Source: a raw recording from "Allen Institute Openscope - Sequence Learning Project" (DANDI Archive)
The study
Head-fixed mice on a running wheel passively watch three 2 s natural movie clips (A, B, C) while two-photon microscopy images four visual cortical areas. It asks whether cortical neurons come to predict a learned sequence, and whether this is common to several areas.

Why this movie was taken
It is one recording of many, not chosen for its content. Awake male mouse 690567 (144 days; Cux2-CreERT2;Camk2a-tTA;Ai93) is 59 min into a training session, in the random-order part after 500 A-B-C repeats; one earlier training session. Area AM, 175 µm deep. GCaMP6f in upper-layer excitatory neurons brightens when a cell fires. Left: fluorescence. Right: same field as dF/F against each pixel's clip median, 0% black to +81% white; steady brightness is removed and speckle is noise. 1.21 µm per pixel; 142 frames over 59.32 s, about 0.42 s each, four raw frames averaged, smoothed, so fast events blur. Onsets (s): A 0.8, 8.8, 22.8, 32.9, 40.9, 46.9, 48.9, 52.9; B 2.8, 4.8, 12.8, 24.9, 26.9, 36.9, 56.9; C -1.2, 10.8, 14.8, 30.9, 34.9, 38.9, 54.9, 58.9; grey 6.8, 16.8, 18.8, 20.8, 28.9, 42.9, 44.9, 50.9. Mean running speed is 0 at 9-15, 24-27 and 42-48 s, otherwise 14-54 cm/s.

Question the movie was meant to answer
Which cells change in brightness, when, and does this relate to the clips, grey screen or running?

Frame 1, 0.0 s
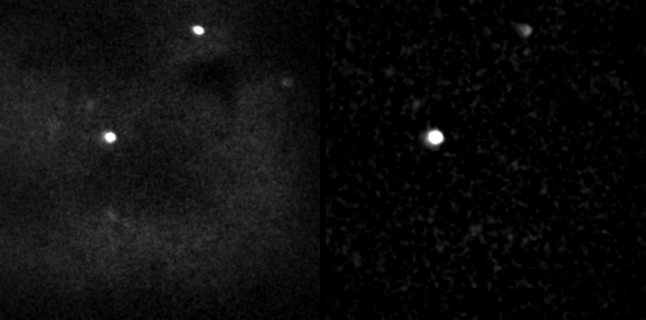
The system is a patch of upper-layer cortex in AM, a higher visual area. Its excitatory neurons receive visual input from V1 and other areas, along with feedback and signals tied to arousal and movement. When one of these neurons fires, calcium enters through voltage-gated channels and binds GCaMP6f. The indicator brightens within tens to hundreds of milliseconds and fades more slowly, so each bright soma reports a recent burst rather than single spikes. The clips now come in random order after 500 A-B-C repeats, so the recording can test whether cells follow a clip, the grey screen or running, although one minute gives few repeats of each.

At this moment the mouse is running and clip C has been on for 1.2 s. Activity is sparse. One neuron is far above its own median, saturating the dF/F scale, so it has probably just fired a strong burst. A second bright soma, near a dark patch that is probably a blood vessel's shadow, shows only a modest rise, so much of its brightness is its usual level. A few other somata are faint and near baseline, and the diffuse neuropil shows no common rise. With both C and running present, and the burst's onset unseen, neither can yet be credited.

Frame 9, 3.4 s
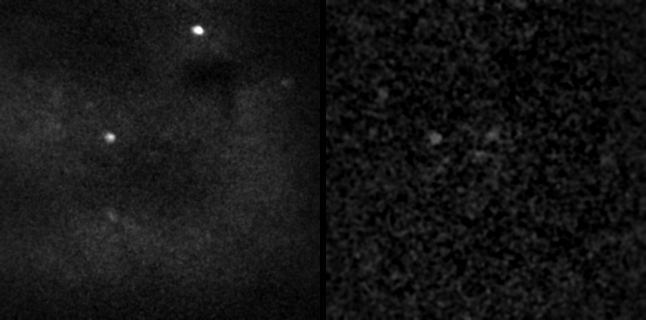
The strongly active neuron is coming down from its burst. Its dF/F is still saturated at 0.4 s, then falls steadily to a faint remnant by 3.4 s, with no new rise when A replaces C at 0.8 s. GCaMP6f usually decays faster than this after a few spikes, so the cell probably carried a large calcium load or kept firing at a falling rate. The bright soma near the vessel shadow returns to its own median yet stays bright, which confirms that its brightness is largely steady.

About 0.9 s into A, several dim, scattered cells or processes rise weakly at 1.7 s. A neighbour beside the fading neuron peaks at 2.1 s, and all are near baseline by 2.9 s. This suggests a brief, sparse response to part of A, but running continues and one trial cannot separate the two.

At 3.4 s, during B, weak speckle rises even in dark margins, so it is probably background rather than neuropil firing.

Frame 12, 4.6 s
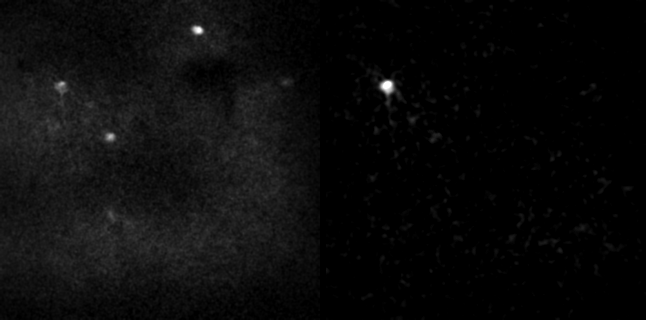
A second neuron, up and to the side of the fading one, has just fired a strong burst. It is at baseline at 4.2 s and saturates the dF/F scale by 4.6 s, so the onset fits within about one frame, in contrast to the slow decline of the first cell. Thin processes leaving its soma also brighten, probably proximal dendrites in which back-propagating spikes open calcium channels, which supports a real multi-spike event.

The burst falls about 1.4 to 1.8 s into B, so it is not a prompt response to B's onset, and it precedes the next B at 4.8 s. A late image feature in B, running or spontaneous firing could each drive it; the repeat of B offers a test at about 6.4 s.

Between the two cells, a neighbour rises weakly at 4.2 s and has mostly faded by 4.6 s. The first neuron is near its median. The field-wide speckle drops as this cell brightens, so the burst is local rather than a shared arousal signal.

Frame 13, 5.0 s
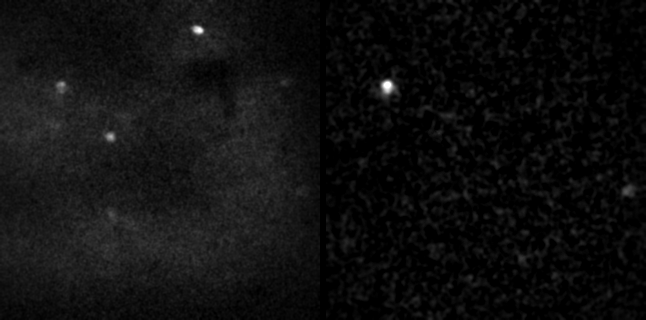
The second neuron has passed its peak and is starting to clear calcium. Its soma is dimmer in raw fluorescence, though its core still saturates dF/F, while the thin processes around it have faded into the background within one frame. Dendrites are known to clear calcium faster than somata because they have more membrane for their volume, so this order fits a burst that has ended or slowed. A small focal shift could also hide them, since fine texture changes across the whole field.

Far from this cell, near the opposite edge, another soma-sized spot rises weakly above its median, probably a neuron firing a few spikes. B restarted at 4.8 s, so the rise could be an early onset response, a late effect of the first B, or spontaneous; one weak frame cannot decide. The first neuron stays near its median. Speckle is up everywhere, including the dark margins, so it does not indicate a shared rise in firing.

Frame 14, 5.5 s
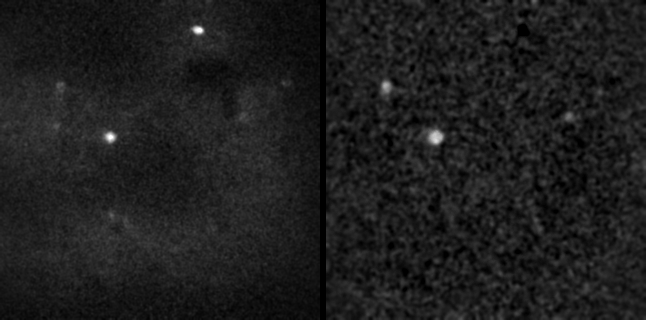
The first neuron fires again just as the second one winds down. Its soma is near its median at 5.0 s and close to the top of the dF/F scale at 5.5 s, so the new burst begins about 0.2 to 0.7 s after B restarted. That could be an early response to B, but the cell showed no new rise at a similar point in the previous B. A visual drive would therefore have to be unreliable or depend on context; running or spontaneous firing remain possible.

The second neuron drops from saturation to roughly half scale in one frame, so it has probably stopped firing and is clearing calcium. Its faster fall strengthens the idea that the first cell's earlier slow decline included continued spiking.

A small spot beside the vessel shadow rises weakly. The far-edge spot seen at 5.0 s is gone, so it is poor evidence for a response. The background lifts everywhere except in the steadily bright soma, as added stray light would, not shared firing.

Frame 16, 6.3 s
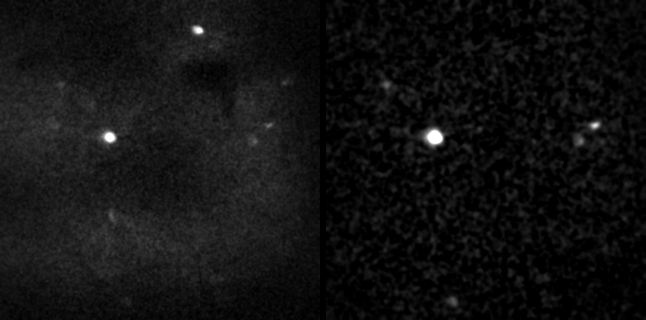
The first neuron's burst is still building. Its soma saturates dF/F by 5.9 s and stays saturated at 6.3 s, so it probably kept firing after the onset seen at 5.5 s. At 5.9 s thin processes brighten beside it, mostly on one side. They are probably its dendrites, and they have faded by 6.3 s while the soma stays bright, the same order as in the second neuron.

The second neuron keeps clearing calcium and is only weakly above its median at 6.3 s, about 1.5 s into the repeated B. The late-B burst has therefore not recurred so far, although the next frame completes the matching window.

At 6.3 s a small elongated spot and a dimmer, round soma rise together beyond the vessel shadow, at different positions from the spot seen at 5.5 s, which has gone. They are probably two neighbours firing late in B, but running continues. A faint ring at 5.9 s lasts one frame, too little to call a response.

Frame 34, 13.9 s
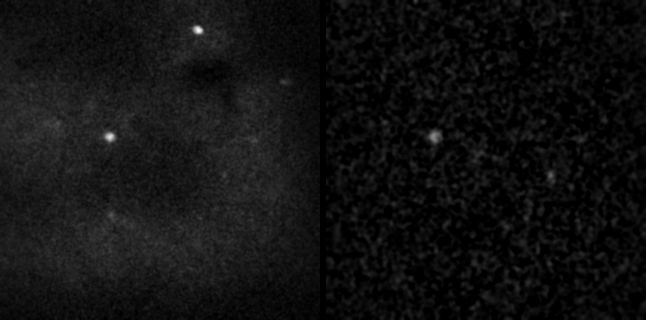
The second neuron fires again at the end of the repeated B, and a different cell answers the switch to grey. The second neuron saturates dF/F at 6.7 s, 1.9 s into B and at almost the same clip phase as its first burst, so a late-B image feature becomes a strong candidate. The round soma past the vessel shadow, already rising in late B, peaks at 7.2 s. At that moment, 0.4 s into grey, a previously quiet soma beyond the second neuron fires; it was at baseline at 6.7 s, as a response to clip offset would be. The bright soma near the vessel follows at 8.4 s with faint dendrites, before A begins, so it fires on top of high resting fluorescence. A far soma then peaks at 9.3 s, 0.5 s into A.

Activity is sparser after running stops at 9 s, but the first neuron still bursts with the mouse still. It reaches its median by 11.4 s, rises at 12.6 s, late in C, and saturates at 13.0 s, so neither running nor B's onset at 12.8 s started it. By 13.9 s it is only modestly raised. It also fired in B, so C selectivity is unproven. In AM, faster running on average goes with lower, not higher, activity (PMC8967903), so the quieter spell need not be lost gain; the stimuli changed too.

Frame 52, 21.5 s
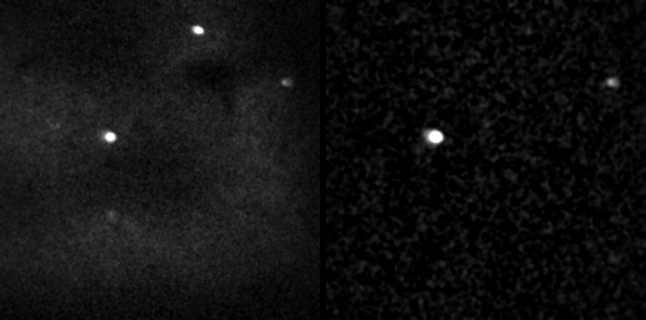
The second neuron fires late in B for a third time, and then the switch to grey recruits a group of neurons in order. At 14.7 s, 1.9 s into B, the second neuron reaches about 54% above its median, then fades by 15.6 s. Mean running speed is still 0 then, so this response does not appear to need running.

The field is quiet at 16.4 s. Grey begins at 16.8 s, and the soma beyond the second neuron fires 0.4 s later, the same delay as in the first grey. The vessel-side soma saturates at 17.7 s as calcium fills its dendrites, and a soma beyond the vessel shadow, near the field's edge, saturates at 18.1 s with fine processes of its own. That edge soma was quiet in the first grey. The first grey followed B and this one C, which favours clip offset or grey itself, and the soma beyond the second neuron does not fire again at 18.8 or 20.8 s, when one grey period runs into the next.

The first neuron is the last to fire. It is low at 17.7 s, rises at 18.1 s and saturates by 18.5 s, with dendrites visible until 19.4 s. Its soma is still saturated at 21.5 s, so it probably kept spiking with no new image. Its firing in B, C and grey argues against clip selectivity.

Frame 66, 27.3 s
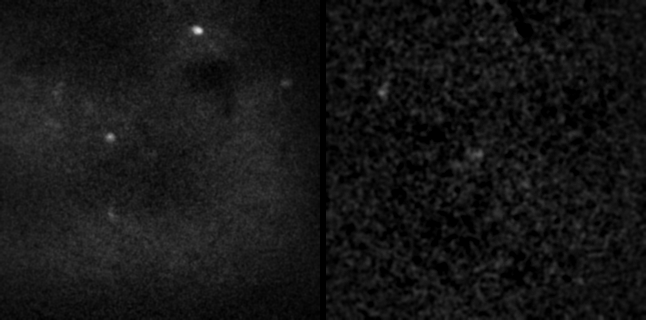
The first neuron ends its long burst, and two clip-linked responses recur, one early in A and one at the end of B. The first neuron's soma falls from saturation at 22.3 s to mid-scale by 23.6 s and its median by 26.5 s. Its raw signal was already sagging after about 20.6 s, before A began and before running stopped at 24 s, so neither started the decline; the burst was probably running out.

At 23.1 s, 0.3 s into A, a soma in the far part of the field rises about 58% above its median and another soma nearby about 31%. The brighter one is in the position of the cell that peaked 0.5 s into the previous A, so an early A feature is a plausible drive.

The second neuron begins to rise at 26.5 s, 1.6 s into B, and peaks at 26.9 s, about 36% above its median, just as this B ends and the next begins. The late-B response has therefore recurred with the mouse still. Both responses at rest, at 14.7 and 26.9 s, are smaller than the two during running, so state may scale the response without being needed for it.

The edge soma beyond the vessel shadow fades steadily from grey into A with no new rise, which fits slow clearing or dwindling firing.

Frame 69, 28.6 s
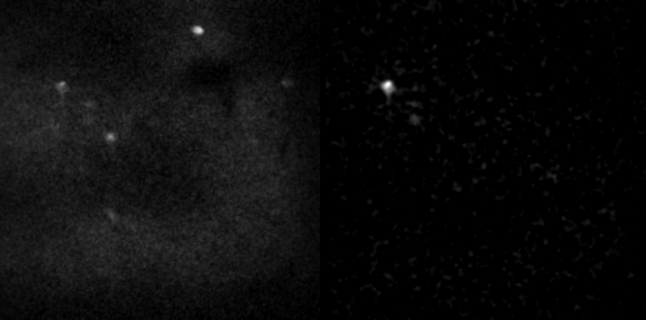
The second neuron has just fired a strong burst late in B, as it has in every B so far. Its soma approaches saturation by 28.6 s, 1.7 s into B and before grey, with a short process, probably a proximal dendrite, also brightening. Five bursts in five B clips, all first visible 1.6 to 1.9 s in, make a late-B image feature the likeliest drive. Running resumed at 27 s, and this burst is larger than the two at rest, so running or arousal may raise the response.

The neighbour between the second and first neurons rises sharply at 28.2 s, about 50% above its median, and is faint by 28.6 s, repeating the order seen at 4.2 and 4.6 s. It did not lead the bursts at 6.7, 14.7 or 26.9 s, so it responds to B less reliably, and its firing is not needed for the second neuron to fire.

Another soma beyond the vessel shadow rises weakly at 27.8 and 28.2 s, then vanishes. The first neuron stays near its median.

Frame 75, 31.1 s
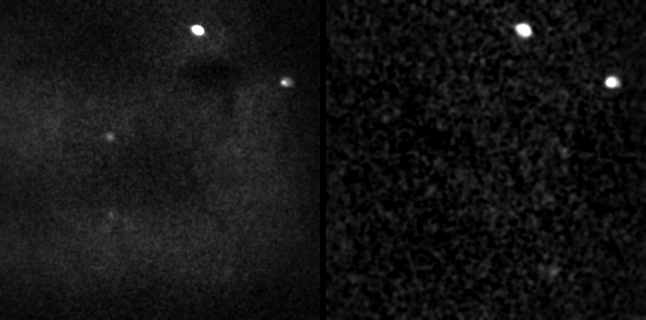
The switch to grey recruits the same small group again, in the order seen at 17.2 to 18.1 s. The soma beyond the second neuron is rising at 29.0 s, about 0.1 s after grey begins, and peaks at 29.4 s. The vessel-side cell fires by 29.4 s, and the edge soma beyond the vessel shadow follows at 29.9 s. The first of these has now fired within about 0.5 s of all three switches from a clip to grey, after B, C and B, which strengthens a link to clip offset or grey; the edge soma joined only the last two. The mouse was running each time.

Calcium fills long dendrites of the vessel-side cell and then of the edge soma, probably through back-propagating spikes. Both arbors fade by 30.7 s while the somata stay saturated, as happened after 17.7 s. The field does not move sideways, though a brief change of focus cannot be excluded. Somatic calcium still outlasts C's onset at 30.9 s, too soon to judge a C response.

The second neuron has cleared by 30.3 s. The first stays near its median, so its earlier burst in grey was not a reliable grey response.

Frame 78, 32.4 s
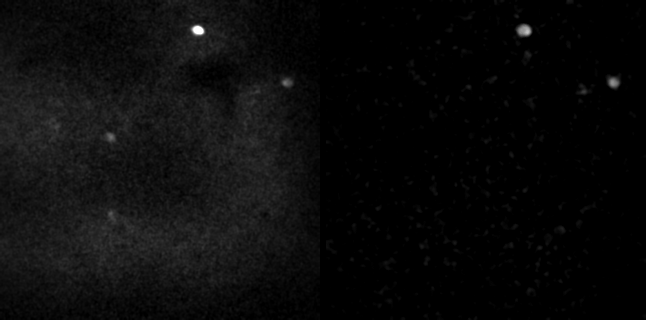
The grey-recruited pair is now clearing calcium during C, and neither cell shows a new burst. The edge soma beyond the vessel shadow falls from saturation at 31.1 s to roughly mid-scale by 32.4 s. The vessel-side cell drops more modestly below saturation and stays bright in raw fluorescence, as expected from its high resting level. Their firing has probably stopped or slowed. The decline follows C's onset, but returning images need not have caused it: the dendrites faded before C began, and after the earlier burst both cells faded while grey was still on.

The first neuron stays near its median 1.5 s into C although the mouse is running, a phase close to its earlier late-C activity, which further weakens a reliable C response. The second neuron is also quiet. A faint patch beside the edge soma at 32.4 s is too brief to interpret.

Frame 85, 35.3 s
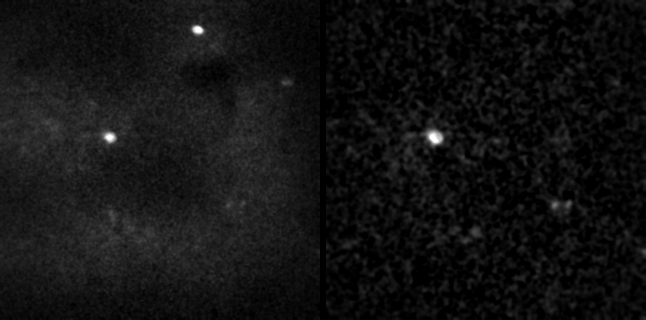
The first neuron becomes active again, weakly during A and then in a strong burst as C begins. Its soma rises to mid-scale with faint side processes, probably dendrites, by 33.7 s, 0.8 s into A. It is near its median at 34.9 s and close to saturation at 35.3 s, about 0.4 s into C. No such burst followed C's onset at 30.9 s, so a visual drive would have to be unreliable or depend on context. Its burst at 5.5 s also came soon after a clip change, but the mouse was running each time.

Three other small spots, probably cells or processes, rise with it at 33.7 s; one of them peaks at 34.1 s, and all are mostly gone by 34.5 s. Two lie where spots rose at 1.7 s, at nearly the same phase of A, so the same cells probably recur and may share an image feature. The somata that fired earlier in A, at 23.1 s, stay quiet this time.

The grey-recruited pair clears to near median by 34.9 s without firing again in A. At 35.3 s two adjacent spots rise modestly; the field-wide speckle is background.

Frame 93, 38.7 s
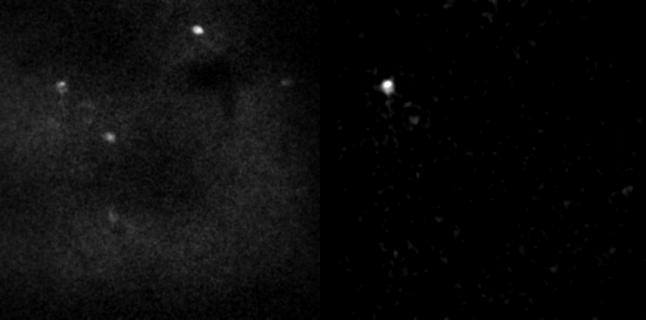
The second neuron fires another strong burst late in B, its sixth in six B clips. It saturates dF/F by 38.7 s, 1.8 s into B, and a thin process, probably a dendrite, brightens beneath it. The six B clips followed A, B and C twice each, so the response does not need the learned A-B order. It occurred twice with the mouse still, though those bursts were the weakest, so a late feature of B is the likely drive, and running or arousal may only scale it.

The neighbour again rises just before it, at 38.3 s, 1.4 s into B, and is faint by 38.7 s. This matches the pairs at 4.2/4.6 s and 28.2/28.6 s, so the two cells may prefer successive image features. The neighbour led only three of the six bursts, all while the mouse ran, and was silent before the running burst at 6.7 s.

The first neuron is still strongly raised at 35.8 s, then clears by 38.3 s without firing anew in B, which again argues against B driving it reliably. The grey-recruited pair shows no new burst.

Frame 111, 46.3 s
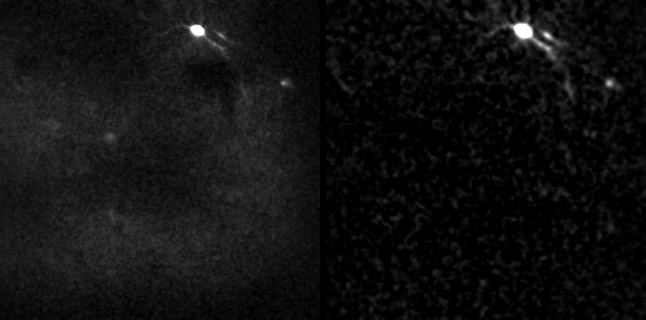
The switch to grey recruits two of the same cells with the mouse still, so their grey-associated firing does not require running. The patch is quiet at 42.5 s, late in A. At 43.3 s, 0.4 s into grey, the soma beyond the second neuron fires, about 50% above its median, and by 43.8 s the vessel-side soma saturates as calcium fills its dendrites. The first of these cells has now fired after all four switches from a clip to grey, following A, B and C, so no particular preceding clip is needed.

By 45.4 s the vessel-side soma is only weakly raised and its dendrites have faded; it rises again at 45.9 s and saturates with dendrites at 46.3 s. This is a second burst. No clip ends nearby and the soma beyond the second neuron hardly responds, so clip offset cannot explain it; sustained grey or spontaneous firing could. The edge soma beyond the vessel shadow also rises at 46.3 s.

At 41.2 s, 0.3 s into A, the far soma that fired early in A at 9.3 and 23.1 s rises again. Another soma is raised from 44.6 s, peaking at 45.4 s in grey. The second neuron had nearly cleared by 40.0 s, and the first stays near its median.

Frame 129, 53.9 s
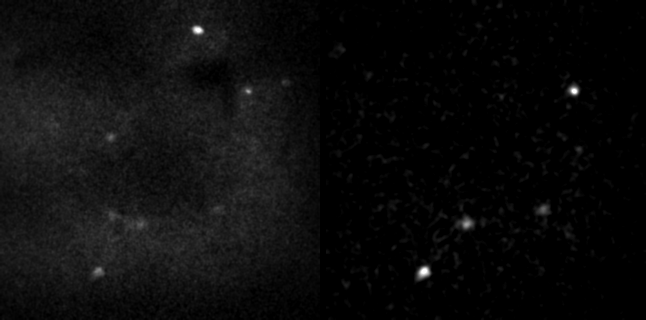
A set of neurons recurs across three A clips in a rough order, while the switch to grey again drives the soma beyond the second neuron. In the first A two far somata rise at 47.1 s, 0.2 s in and while the mouse is still; the brightness then passes to a spot beside the vessel shadow, a soma below it and another far soma, all strongest at 48.0 s, 1.1 s in. In the second A the early pair is almost silent, and the later group returns weakly at 49.6 to 50.1 s. In the third A one early soma rises weakly at 53.0 s, and by 53.9 s the vessel-shadow spot is strong and one far soma nearly saturates, with another moderate. All are near median in grey at 51.3 and 52.6 s. Different cells probably follow different parts of A, with variable strength.

At 51.3 s, 0.4 s into grey, the soma beyond the second neuron fires strongly, its fifth response to five clip-to-grey switches. The vessel-side neuron, clearing through two As with its dendrites gone by 47.5 s, shows only a slight rise at 51.7 s, so its grey response is less reliable even with running.

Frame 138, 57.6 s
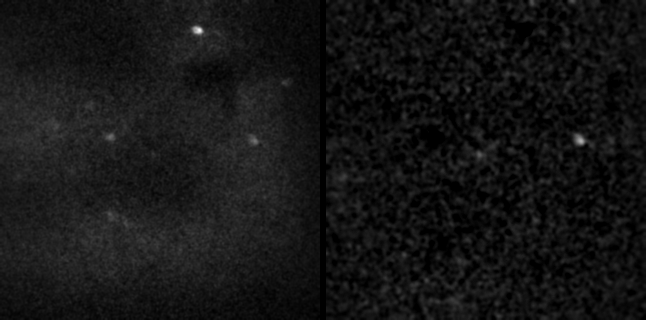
The A-active group falls silent, and a different pair takes over during C. The A cells are back near median by 54.7 s, still within A, so their firing was brief and probably followed part of the clip rather than its whole length.

After a quiet frame at 55.1 s, a round soma beyond the vessel shadow and a smaller elongated spot near it rise together 0.6 s into C. The soma peaks at 56.4 s, about 65% above its median, while the spot stays modest and is nearly gone by 57.2 s. They lie where the pair rose together late in B at 6.3 s, so their activity is not specific to C, and neither clear rise followed the five earlier C onsets in this recording. The spot may be a second cell or one of the soma's dendrites, since the two were active together both times.

The soma is still at about mid-scale at 57.6 s, so it probably fired longer than the A cells. B is only 0.7 s old, too early to test the second neuron's late-B burst. Running continues throughout, so it cannot explain the switch between groups by itself.

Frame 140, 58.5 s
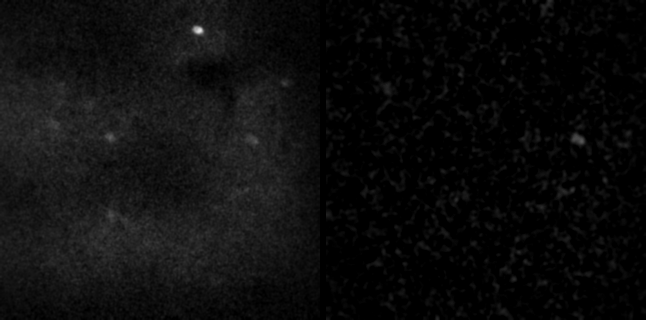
The round soma beyond the vessel shadow is still clearing calcium, and the second neuron may be starting its usual late-B response. The round soma falls steadily from about mid-scale at 57.6 s to a modest rise by 58.5 s, with no new burst in B. Its signal outlasts the end of C by more than 1.5 s, which probably reflects a large calcium load or some continued spiking.

No burst of the second neuron is visible 1.2 s into B, but at 58.5 s, 1.6 s in, a faint rise appears at its position. Its earlier bursts first became visible 1.6 to 1.9 s into B, so the timing fits and the next frame is the test. Its neighbour, which led three of the earlier bursts, shows no rise.

A soma-sized spot at the far edge is weakly raised at 57.6 and 58.1 s, then gone. The vessel-side cell is bright but near its median, so it shows only its high resting fluorescence.

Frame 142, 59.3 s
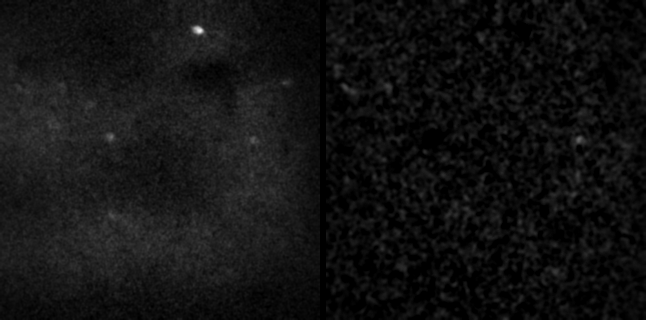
The second neuron fires at the very end of B once more, its seventh response in seven B clips. The soma rises faintly 1.6 s into B and reaches about 39% above its median at 58.9 s, as B gives way to C. The rise began too early for C to have caused it. The mouse is running, yet this burst is about as weak as the one at 26.9 s at rest, so running alone does not set its strength. Its neighbour stays silent, so the second neuron again fires without that lead.

By 59.3 s the soma is only about 10% above its median, as fast a fall as after 26.9 s, which suggests a short burst. The round soma beyond the vessel shadow is now only slightly raised. Two faint spots near the edge, 0.4 s into C, are too brief to assign.

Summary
In this patch of AM, each upper-layer neuron integrates visual, feedback and arousal-related input, and GCaMP6f reports its recent firing as calcium entering the soma and dendrites. Activity stayed sparse and passed between small groups, with no patch-wide rise. A faint field-wide flicker followed the screen content by equal amounts in dark margins and bright tissue, so it is probably stray light.

- First neuron: it burst at the start (by 0.0 s), at 5.5–6.7 s, 13.0 s, from 18.5 to 22.3 s and at 35.3 s, in B, C and grey.
- Second neuron: it fired at the end of all seven B clips: 4.6, 6.7, 14.7, 26.9, 28.6, 38.7 and 58.9 s.
- Offset soma beyond the second neuron: it fired within about 0.5 s of all five switches from a clip to grey (7.2, 17.2, 29.4, 43.3, 51.3 s), but not when grey followed grey.
- Vessel-side neuron: it fired in four of five grey periods (8.4, 17.7, 29.4, 43.8 and 46.3 s). An edge soma often joined it.
- A-active group: two far somata rose 0.1–0.5 s into several As; others followed at 0.5–1.3 s (clearest at 48.0 and 53.9 s).
- Round soma and adjacent spot: active at 6.3–7.2 s (late B into grey) and 55.5–56.8 s (C).

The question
The movie answers much of it. The second neuron follows a late part of B: it fired in seven of seven B clips, after A, B or C, and twice with the mouse still. The offset soma follows the end of any clip, at rest or running. The A group follows parts of A with variable strength. The vessel-side neuron prefers grey but is less reliable. The first neuron follows neither one clip nor running. The round soma is not tied to C. Other recordings of the same field support this: a cell at the second neuron's place fired late in nine of nine B clips three days earlier, and in six of eight four days later with the mouse still throughout. Running is thus not required; it may scale responses, but the last burst was weak despite running, and in AM running on average goes with lower activity (PMC8967903). Sequence prediction is not tested.

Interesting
1. Ordered firing of neighbours. A neighbour rose about 0.4 s before the second neuron at 4.2/4.6, 28.2/28.6 and 38.3/38.7 s, but not before the other four bursts. It is therefore not a necessary trigger; the two may prefer successive image features. I am fairly sure of the order. Many B trials at full frame rate, with frames shuffled or reversed, would separate image timing from circuit order; stimulating the neighbour alone would test coupling.

2. Dendrites lose signal before somata. In the vessel-side cell, dendrites filled with each strong burst (17.7, 29.9, 43.8, 46.3 s) and faded within about a second while the soma stayed bright. In layer 5 V1 neurons calcium also rises and decays faster in dendrites than somata (PMC6974354). The field hardly moved sideways, so motion is unlikely; several planes plus electrical recording would test focus and spiking.

3. Long, loosely timed bursts. The first neuron stayed saturated on the dF/F scale from 18.5 to 22.3 s in unchanging grey, though its raw signal sagged from about 20.6 s. This could reflect persistent input or intrinsic excitability. It does not resemble the brief, widespread epileptiform events found in some GCaMP6 lines (PMC5604087). I am confident of the duration, not the cause. Targeted patch recording, pupil tracking and long grey periods would help.

